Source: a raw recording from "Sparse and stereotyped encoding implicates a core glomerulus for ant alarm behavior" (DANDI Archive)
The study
The authors image the antennal lobe, the brain's first smell centre, in living clonal raider ants (Ooceraea biroi) given alarm pheromones, general odorants or paraffin oil (negative control), to ask how alarm pheromones are represented across glomeruli and how alike this is between individuals.

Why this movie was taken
It is one of many recordings in the unilateral alarm pheromone series, across ants and odours; it was not chosen for what it shows. A 92-99-day-old adult worker (ObirOrco-QF2, 15xQUAS-GCaMP6s, ie1-DsRed) received 12% 6-methyl-5-hepten-2-one from 2.3 to 7.3 s. GCaMP6s in olfactory sensory neurons brightens as calcium rises. Right antennal lobe; up is lateral, right is anterior, though the picture may be rotated or mirrored. Left: fluorescence, dim planes brightened. Right: rise over the first two volumes, black 0% or less to white +177%; falls are not shown. Each of 40 frames (0-47.18 s, about 1.2 s apart) is a maximum projection of 8 planes 15 µm apart, 35-140 µm deep, so depth is lost. 0.385 µm per pixel. Sideways motion was corrected; depth drift and bleaching were not, and movement can cause speckle, patches or bright edges at right.

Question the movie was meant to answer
Does calcium in the antennal lobe change around this odour stimulus and, if so, where, when and for how long?

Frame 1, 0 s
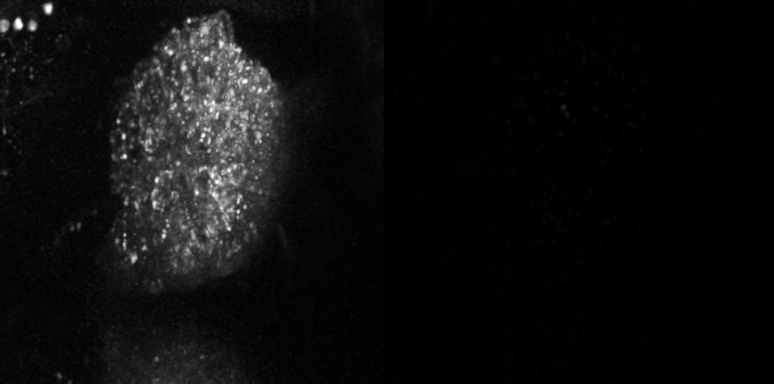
The antennal lobe is filled with the axon terminals of olfactory sensory neurons, whose cell bodies sit in the antenna. Each neuron typically expresses one odorant receptor together with the co-receptor Orco, and axons sharing a receptor generally converge on one glomerulus, where they synapse onto projection neurons and local interneurons. Clonal raider ants have roughly 500 glomeruli (PMC11265976), so an odour's identity can be carried by which of them are active. When odour makes the sensory neurons fire, spikes reaching the terminals open voltage-gated calcium channels. GCaMP6s reports that presynaptic calcium, with a decay slow enough to outlast the spikes.

The experiment will test which terminals respond to 6-methyl-5-hepten-2-one, released towards the antenna from 2.3 s. A few other ants, such as Lasius fuliginosus, use it as an alarm pheromone (PMC6153775); the alarm blend identified in the clonal raider ant itself is 4-methyl-3-heptanone and 4-methyl-3-heptanol (PMC9941220).

For now the lobe is at rest, before odour. Resting GCaMP6s outlines it as a dense, granular oval of neuropil, with bright puncta that are probably axon varicosities or bundles; individual glomeruli blur together because the depths are projected. The few bright round bodies outside the lobe are probably cell somata, of uncertain identity. The rise map is almost empty, but this volume is part of its own baseline, so that does not prove the terminals are silent: steady spontaneous firing would be hidden.

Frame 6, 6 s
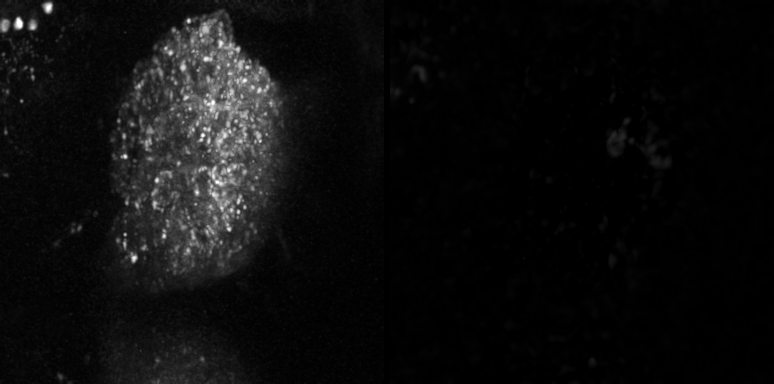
A small group of sensory neuron terminals on the anterior side of the lobe is probably starting to load with calcium, while the odour is still on. By 6 s a compact, ring-like patch has appeared there, with a looser patch beside it nearer the lobe's edge. A ring would fit a single glomerulus, because in honeybees sensory axons end mainly in the outer rim (PMC4148592). A rise confined to so few terminals would fit a molecule that excites only a few receptor types.

The rise is small, averaging about 11%, and rests on one volume, but it is well above the 2% or so that the same terminals showed at 2-5 s. Detectable calcium loading therefore began between about 5 and 6 s, roughly 2.5-4 s after the valve opened. Odour travel to the antenna and the volume time are both part of that delay, so it is not the neurons' own latency.

Before 6 s the map holds mostly thin, shifting streaks, probably slight movement. The faint spot outside the lobe, present since 4 s, is probably not glomerular; it could be movement of the puncta there. Most terminals show no clear rise.

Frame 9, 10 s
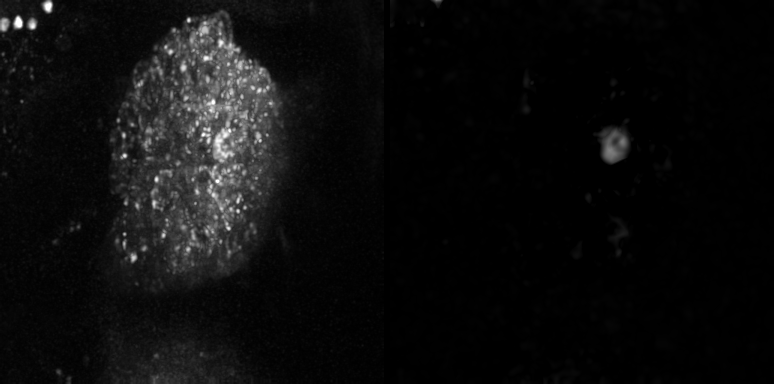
Sensory neuron terminals in what is probably one glomerulus are now clearly loading with calcium, so the tentative response at 6 s was real. The same compact anterior patch strengthens in each volume. By 7 s, as the odour valve closes, its rise averages about 27% and its GCaMP6s already shows as a bright curved rim in the resting image; by 10 s the rise is about 50%. The rim outshines a small dark centre, which supports the idea of terminals packed around a glomerular shell, though projection could merge neighbouring glomeruli.

Calcium keeps climbing after the valve closes at 7.3 s. GCaMP6s usually approaches its peak within about a second of firing, so its slowness alone probably does not explain this. More likely the neurons keep firing, because odour lingers around the antenna or receptors shut off slowly. The jump between 8 and 10 s comes with a change in the puncta just posterior, so a small depth shift probably adds to it.

The looser patch near the lobe's edge fades rather than growing, so it was probably movement or, at most, a brief weak response. Faint new patches medial to the glomerulus are equally uncertain, and most terminals still show no clear rise.

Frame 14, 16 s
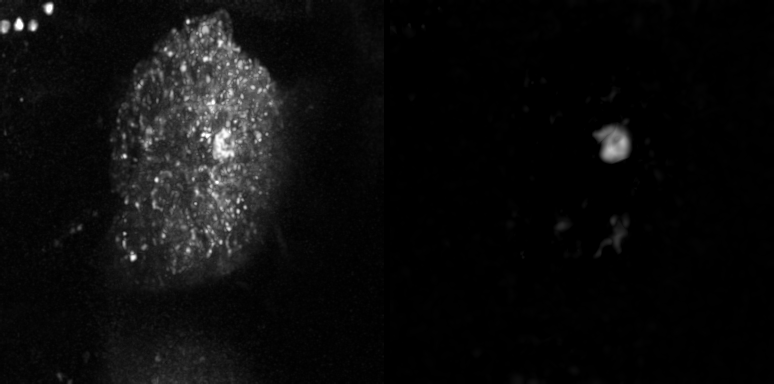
Calcium in the anterior glomerulus climbs further and begins to level off, with no decline yet more than 8 s after the valve closed. The gain is larger up to about 13 s than from 13 to 16 s, and GCaMP6s has roughly doubled there. The active patch is about 12 µm across. A plateau this late suggests the sensory neurons still fire, probably on lingering odour, with calcium entry now nearly balanced by clearance. Slow depth drift could contribute, since puncta outside the lobe have mostly faded while the round somata beside them have not, but it would not easily brighten one compact glomerulus alone.

A wedge of terminals on its posterior-lateral side, only hinted at by 10 s, holds its shape from 11 s behind a thin dark gap. It may be a neighbouring glomerulus or a lobe of the same one, so "one glomerulus" was perhaps too firm.

The main medial patch stays in place rather than vanishing, but its ragged, changing outline leaves weak calcium and drift equally plausible. Most other terminals show no clear rise.

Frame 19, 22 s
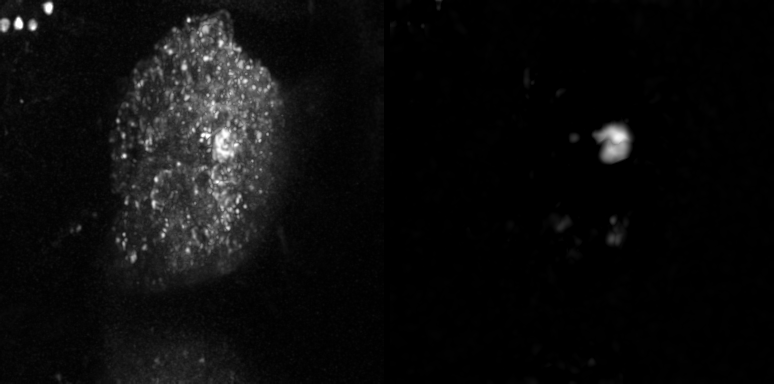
Calcium stays high in the anterior terminals almost 15 s after the valve closed, with no overall decline, so the sensory neurons are probably still being driven, perhaps by lingering odour. The two halves of the patch now differ on the rise map: the medial half stays level near 110%, while the lateral half grows from about 73 to 119% and a small focus in it nears the top of the scale. This could mean that terminals of two neighbouring glomeruli load at different rates.

Drift is the stronger explanation. In the fluorescence itself the lateral half hardly brightens over these six seconds, so its growing rise probably comes from one depth with a dim baseline. Between 16 and 17 s the dark centre gives way to a curved seam, the wedge joins the lateral half, and a small spot appears just posterior, while puncta elsewhere in the lobe also change. Such a simultaneous switch suggests a small tissue shift. The seam may mark a boundary between glomeruli, or only the line where one imaged depth takes over from another in the projection, so the earlier shell reading is weaker.

The posterior spot then fades slightly instead of growing, and the medial patches weaken and change shape, so neither is convincing as an odour response.

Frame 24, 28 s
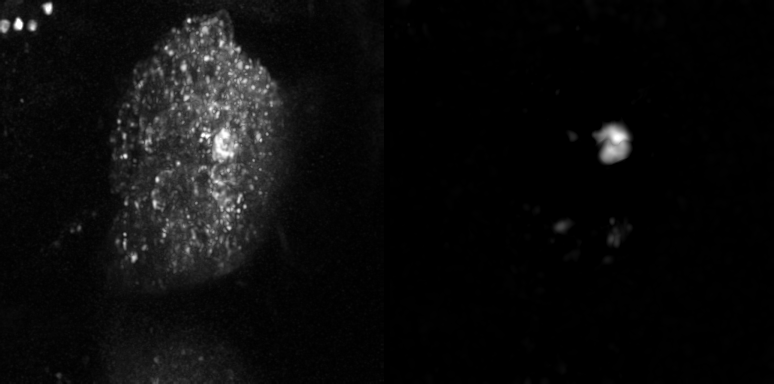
The anterior terminals hold their high calcium for another six seconds, until about 20 s after the valve closed. GCaMP6s signals usually fall within seconds once firing ends, so calcium entry probably still matches extrusion and uptake. Lingering odour or slowly deactivating receptors could drive it; unusually slow calcium clearance in these terminals is another possibility. In flies, odour-evoked calcium in sensory axons can also outlast the stimulus (PMC5960692).

Within the patch, the two halves briefly trade places. At 24 s the lateral focus drops by about a fifth and the medial half gains slightly, with a change in the seam between them; by 28 s the focus has recovered and its brightest part touches the top of the rise scale. Calcium does not fall in the patch as a whole. Such a reversible exchange is probably a small depth movement carrying different parts of the terminals through the imaged planes, rather than two glomeruli changing their firing in opposite directions. It weakens the case that the halves load at different rates.

No further terminals clearly join. The posterior spot keeps fading and the medial patches only flicker, so prolonged activity here has not visibly spread to sensory terminals elsewhere in the lobe.

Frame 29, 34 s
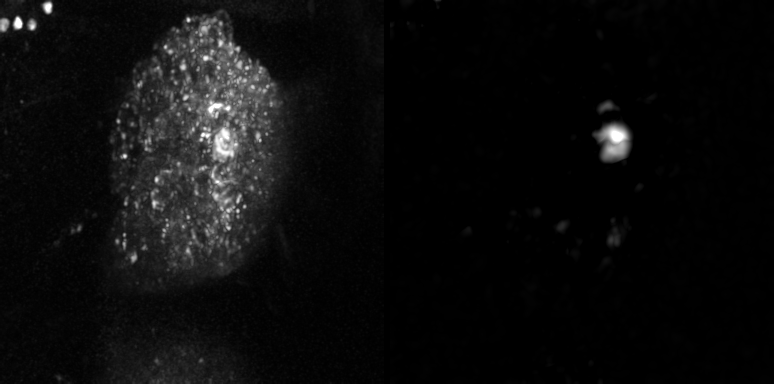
A second, smaller group of sensory neuron terminals brightens just lateral to the active patch, about 22 s after the valve closed, though whether calcium or movement lights it is unclear. A crescent appears faintly at 29 s, is clear by 30 s and then holds. GCaMP6s brightens there in the lobe image too, from below its starting level to about a quarter above it, so this is more than map noise. The crescent could be part of a neighbouring glomerulus's rim, recruited late or firing spontaneously; with one trial, the odour link is weak.

A depth shift is a real alternative. The lateral focus gains on the rise map in the same step while the medial half slips a little, the same kind of exchange as at 24 s, and the planes lie 15 µm apart, so a bright rim could slip into view. Against that, most puncta elsewhere keep their pattern, and the rise takes two volumes.

The main response otherwise persists: the lateral focus has been at the top of the scale since about 29 s, hiding any further gain, while the medial half stays roughly level. Its sensory terminals therefore show no recovery almost 27 s after the valve closed. The posterior spot has nearly gone, and the medial patches still only flicker.

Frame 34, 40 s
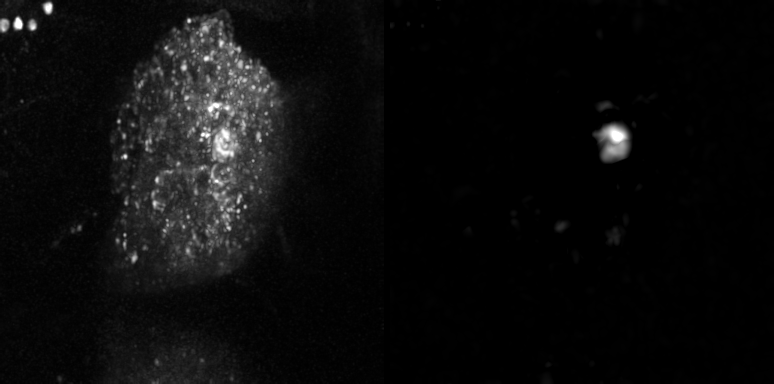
Calcium in the main anterior terminals remains high almost 33 s after the valve closed. Their medial half is slightly dimmer at 40 s than at 34 s, by about 4% in brightness, but the rest of the lobe dims by about the same amount. Bleaching of GCaMP6s or slow depth drift therefore explains the loss without any waning of sensory firing. The lateral focus stays at the top of the scale, where a small fall or rise would be hidden.

The lateral crescent loses half or more of its gain, mostly in one step between 37 and 39 s, while the neighbouring lateral focus holds and nearby puncta also change. A brief, weak calcium rise that is now being cleared could fit, but an abrupt drop fits a slight depth change better, so its link to the odour remains weak.

The seam and most puncta keep their arrangement, which argues against a large shift. No new terminals clearly join, and the medial patches still only flicker.

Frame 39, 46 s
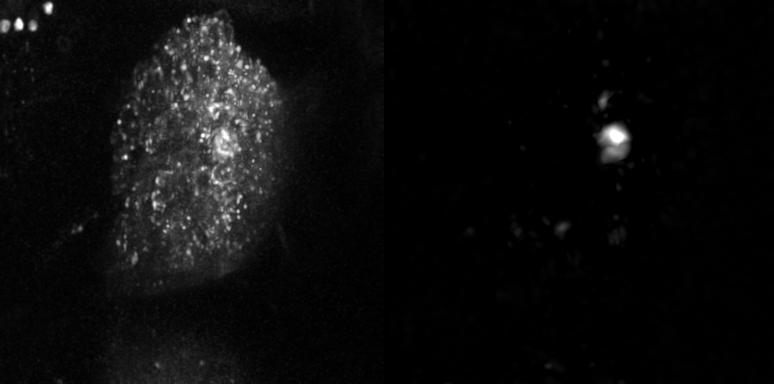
Calcium in the anterior sensory terminals is still high almost 39 s after the valve closed. The medial half dims on the rise map, from about 100% at 40 s to 81% at 46 s, mostly in the last volumes, while the lateral half gains and its focus stays at the top of the scale. Waning firing in the medial terminals, perhaps in an adjoining glomerulus that recovers sooner, is one possibility.

A small tissue shift is more likely, because the halves again change in opposite directions, as they did at 24 s. From 42 s the lateral crescent also gives way to an elongated patch slightly farther lateral, just as the neighbouring bright rim opens into a more complete ring, and by 46 s faint specks dot the map. Calcium clearing from fixed terminals would fade in place, so the crescent now looks more like a rim moving through the planes than late recruitment.

No new glomerulus convincingly joins. The localized response has therefore lasted about 40 s without returning to baseline, and with the movie almost over, its full duration will probably remain unknown.

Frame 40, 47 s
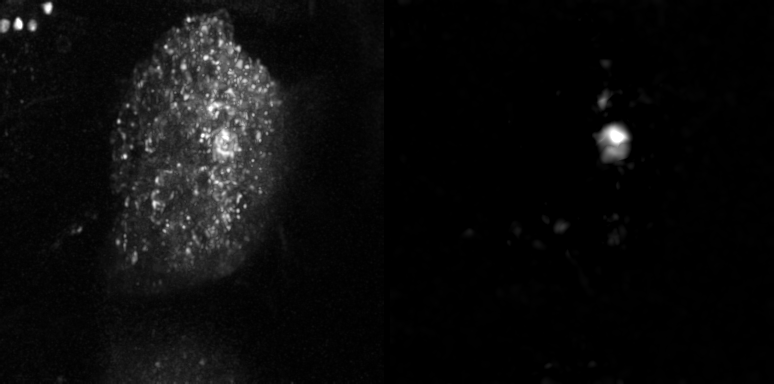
The anterior sensory terminals end the recording with their calcium still high, almost 40 s after the valve closed. The lateral focus remains at the top of the rise scale, and the medial half dims no further and is slightly brighter than at 46 s, which fits flicker or a small depth change better than recovery. The elongated lateral patch and the medial specks change little, and nothing new joins.

Overall, this odour presentation was followed by a rise that began between about 5 and 6 s, was clear by 7 s and climbed steeply until about 15 s. The patch as a whole then gained a little more by the mid-twenties and persisted near that level, in one glomerulus or a few adjoining ones. A response this restricted fits an odour that excites few receptor types, although weak rises or inhibition elsewhere could be missed. Lingering odour, prolonged firing and slow calcium clearance remain possible causes of the persistence, with drift perhaps adding to it. A paraffin oil control and repeat trials would be needed to tie the response firmly to the pheromone.

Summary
Each olfactory sensory neuron sends an axon from the antenna into the lobe, where axons sharing a receptor generally converge on one glomerulus. Firing opens presynaptic calcium channels, and GCaMP6s reports the calcium that enters.

At 0 s the terminals show only resting signal. With odour on from 2.3 to 7.3 s, a compact anterior group, about 12 µm across, begins to gain calcium between about 5 and 6 s. The gain is clear by 7 s, in the resting image too, and climbs steeply until about 15 s, when GCaMP6s has roughly doubled. Between 16 and 17 s a probable small tissue shift replaces its dark centre with a curved seam. The lateral half then grows further on the rise map, dips at 24 s and reaches the top of the scale by about 29 s, but its fluorescence hardly changes, so drift probably makes much of this growth. The medial half stays roughly level and is somewhat dimmer late on, as is the rest of the lobe. Both remain raised at 47 s.

A lateral crescent appears at 29-30 s and gives way to an elongated patch from 42 s, probably through drift. Sustained firing, lingering odour or slow clearance could explain the persistence.

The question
The movie answers partly. Calcium in sensory terminals does rise around this stimulus, in one anterior glomerulus or a few adjoining ones. Onset falls between about 5 and 6 s, some 2.5-4 s after the valve opened, a delay that includes odour travel. The rise lasts about 40 s, to the final frame at 47 s, without returning to baseline, so its full duration is unknown.

Most of the lobe shows no clear rise, although falls are hidden and weak rises could be missed. Depth drift makes the later growth, lateral patches and medial flicker uncertain. A second trial of this odour in the same ant, and trials in three other ants, also show a compact anterior patch raised to the end, though movement is strong in some. That supports an odour response, but no paraffin oil control was available, so the pheromone is not proved to be the cause.

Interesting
1. The terminals' calcium outlasts the odour by almost 40 s. This could prolong an alarm signal, or reflect residual odour, slow clearance or a drift offset. In another trial of the same ant, with 4-methyl-3-heptanol, what is probably the same glomerulus starts bright and loses about 60% of its brightness over 47 s, against about 35% for the lobe. This fits slow recovery from an earlier stimulus, though inhibition or drift could contribute. I am fairly sure of the persistence, unsure of its cause. Measuring odour at the antenna with a photoionization detector, recording antennal spikes and imaging longer would separate these.

2. The active patch has two halves that behave differently on the rise map. They could be adjoining glomeruli with different receptors, or parts of one. Confidence is low: the halves trade brightness at 24 s and again at 44-46 s, their difference follows changes in puncta elsewhere in the lobe, and the seam may only mark where one imaged depth takes over from another. Finely spaced planes, repeat trials at several concentrations and anatomical glomerular reconstruction would test this.

3. Resting GCaMP6s outside the active patch dims by about 22% between 0 and 40 s, fastest in the first 17 s. Lower spontaneous firing or presynaptic inhibition could do this, but bleaching or drift is more likely, since puncta outside the lobe also fade, so confidence in a biological cause is low. Mapping falls, comparing odour-free and paraffin oil trials, and blocking GABA receptors would help.

